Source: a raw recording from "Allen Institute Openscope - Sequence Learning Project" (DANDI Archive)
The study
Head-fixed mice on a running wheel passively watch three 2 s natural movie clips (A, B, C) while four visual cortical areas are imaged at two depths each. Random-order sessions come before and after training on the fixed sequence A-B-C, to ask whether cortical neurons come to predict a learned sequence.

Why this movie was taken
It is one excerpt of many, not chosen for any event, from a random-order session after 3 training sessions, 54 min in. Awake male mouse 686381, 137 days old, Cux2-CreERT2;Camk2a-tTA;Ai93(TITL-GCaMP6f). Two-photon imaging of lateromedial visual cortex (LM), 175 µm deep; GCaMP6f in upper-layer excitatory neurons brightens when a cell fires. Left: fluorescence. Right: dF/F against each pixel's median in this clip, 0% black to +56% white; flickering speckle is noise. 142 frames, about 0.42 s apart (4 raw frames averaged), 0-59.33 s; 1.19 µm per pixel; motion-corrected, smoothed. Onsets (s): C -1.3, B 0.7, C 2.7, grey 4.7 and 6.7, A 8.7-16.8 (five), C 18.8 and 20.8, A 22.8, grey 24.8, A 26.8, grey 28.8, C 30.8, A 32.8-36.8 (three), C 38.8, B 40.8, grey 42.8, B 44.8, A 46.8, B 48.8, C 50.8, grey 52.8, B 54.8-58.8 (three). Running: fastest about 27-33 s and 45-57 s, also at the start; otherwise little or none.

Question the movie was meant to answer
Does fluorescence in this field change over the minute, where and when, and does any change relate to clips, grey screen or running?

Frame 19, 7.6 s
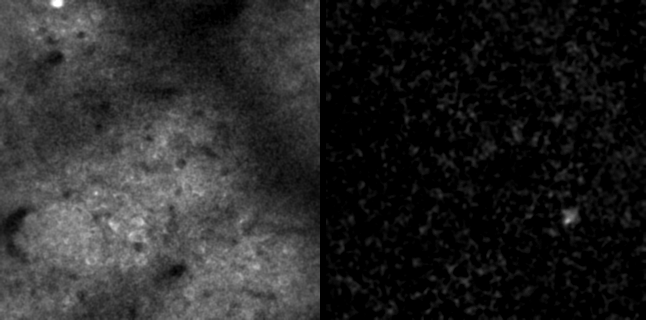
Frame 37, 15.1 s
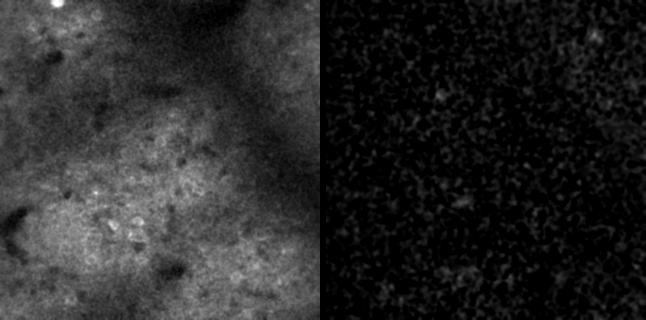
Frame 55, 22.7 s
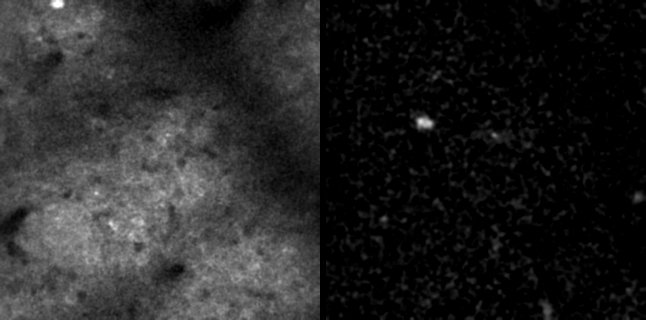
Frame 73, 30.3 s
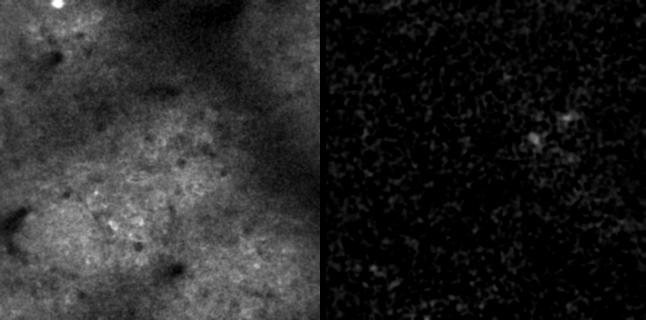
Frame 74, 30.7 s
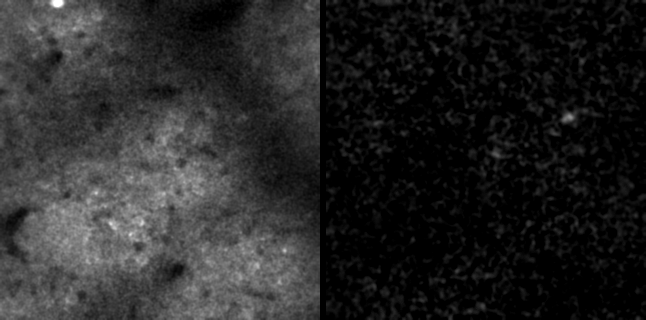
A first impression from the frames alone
One LM excitatory neuron answers loss of the clip, whichever clip was lost, but not grey after grey. Frames and notes: this soma reaches or approaches the top of the dF/F range after all five clip-to-grey changes (examples at 5.0, 25.2, 43.8, 53.4 s), following A, B or C, and is not re-excited when grey follows grey. It also fires at about 20-22 s during the paired C clips with no grey screen. Known: OFF, offset and contrast-decrement responses exist in visual cortex. Inference: the cell signals loss of local image content rather than grey itself; a learned or omission signal is not needed, because the notes report a matching cell before training. A nearly all-or-none response from a single cell in so sparse a field is striking.

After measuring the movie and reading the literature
One neuron signals each movie-to-grey switch, weeks apart
In one mouse's visual cortex, a single nerve cell lit up at all 13 recorded moments when a film clip gave way to a grey screen, in two one-minute excerpts taken 19 days apart (before and after training), although in the later one it also lit up at four other moments.

One upper-layer neuron in mouse LM fires when the film stops. In the main movie it brightened at 5 of 5 changes from a clip to grey, by 72-139%, after A, B or C, while surrounding neuropil stayed within 5%. The response was transient and did not recur when grey followed grey. It was the only one of 76 detected cells to respond on at least half of these changes, and the association survives correction for picking the best cell (label shuffle p = 0.0014). Motion, duplicated frames and neuropil do not explain it.

The stronger evidence is independent. In the same mouse 19 days earlier, before any sequence training, an unguided scan again picked out one cell: 8 of 8 clip-to-grey changes, 0 of 3 grey-to-grey, 0 of 7 grey-to-clip and 0 of 12 clip-to-clip. Local registration predicts its position to about one pixel and the somata look alike, so I take it to be the same neuron: 13 of 13. The mouse ran throughout the earlier events and was slow or still at four of the five later ones.

It is not exclusive. In the main movie 4 of 9 discrete rises came elsewhere: two in paired C clips, though four other C presentations gave nothing, and two rebounds about 2 s into grey. Peak size varies about twofold within a session, so 'all-or-none' holds for occurrence only. Responses after B were somewhat smaller (post hoc p = 0.029).

What is seen is reliable firing at the transition in one cell of one mouse. What is untested is the trigger: local darkening, loss of contrast or motion, rebound from suppression, or an eye movement at the switch. Clip pixels, receptive field and eye records are missing, and a population test for eye closure was uninformative. The first reader's 'loss of local image content' is therefore one option within a broad OFF or offset account, which I favour at 85%. A learned or omission signal is unnecessary, because the response precedes training.

Frame averaging limits latency but cannot create the effect; excerpting means 13 of 13 covers two minutes only.

No source paper was found. Offset responses in layer 2/3 excitatory cells are already described (PMC7043888), average offset responses appear in another OpenScope dataset (PMC10192216), and cells raised in grey form known clusters (PMC12094227). No comparable cell appeared in four other movies. What remains new is modest: one LM cell keeping this role with full reliability across 19 days and training.

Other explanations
(a) Within the 85%: local-luminance OFF about 45%, contrast or motion loss about 25%, rebound from suppression about 15%; not separable here. Longer preceding clip runs did not give significantly larger responses (rho 0.27, p 0.36, 13 events), a weak test.
(b) Grey-identity cell with fast adaptation: against, 0/4 on grey-after-grey, though adaptation could give the same; about 7%.
(c) Blink, eye closure, pupil or arousal at the switch: untested, no eye data. I asked whether the other cells look grey-like at the paired-C events: r 0.06 and -0.03, but true grey events match each other only at r 0.08-0.29, so this cannot tell; about 5%.
(d) Learned omission or prediction error: against, 8/8 before training, random order; about 2%.
(e) Motion, light leak, processing or chance: against, flat ring, small shifts, corrected p and replication; under 1%.

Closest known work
Nearest: PMC7043888 (opened, passages). Ai93 GCaMP6f mice, layer 2/3 excitatory cells, natural images then grey; fluorescence rises after image onset 'or sometimes after stimulus offset'. Same kind of cell; differs in flashed stills, a task and the Slc17a7 driver. Left as new: one LM cell followed across 19 days with 13/13 reliability to movie offsets, absent from the passages read.
PMC10192216 (opened, passages): OpenScope multi-day data; by caption Fig. 9b shows mean dF/F at stimulus-to-grey offset (not viewed). ROI means, Gabor and flow stimuli.
PMC12094227 (opened, passages): visual-area unit clusters suppressed by images and raised in grey; omission signals attributed to OFF or rebound.
PMC9072422 (opened, passages): ON and OFF neurons in mouse V1; 895 OFF against 379 ON in one dataset.
PMC10849505 (opened, passages): V1 sequence learning; of 107 B-responsive cells one fired only in the omission. Omission there holds the previous image.
PMC8397750 (opened, passages): V1 movie responses stable in time, not gain, over weeks.
PMC5289925 (not opened, abstract): stable contextual modulation over 14 days in active V1 neurons.

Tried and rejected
Running as driver: events occur at rest and at speed; earlier-session amplitude falls with speed (rho -0.68, p 0.06, 8 events), not significant. Clip-run length: no significant relation. Field-wide offset response: the mean of other cells falls at most clip-to-grey changes. Other offset cells in four movies: none above half, though the same detector finds this cell in both sessions. Population test for eye closure at paired C: uninformative. Motion, duplicate frames, neuropil: rejected.
Could projection, averaging or excerpting produce it? Single plane, no projection. Averaging 4 raw frames blurs latency (0.42 s) and explains apparent near-zero latencies, but cannot create rises of 33-139% tied to switches. dF/F baseline is the clip median; the main-movie trace was remeasured from left-panel intensity. The excerpts are two minutes of two long sessions, so 13/13 may not hold over the full sessions; amplitudes between sessions are not comparable (depth, focus and background differ).

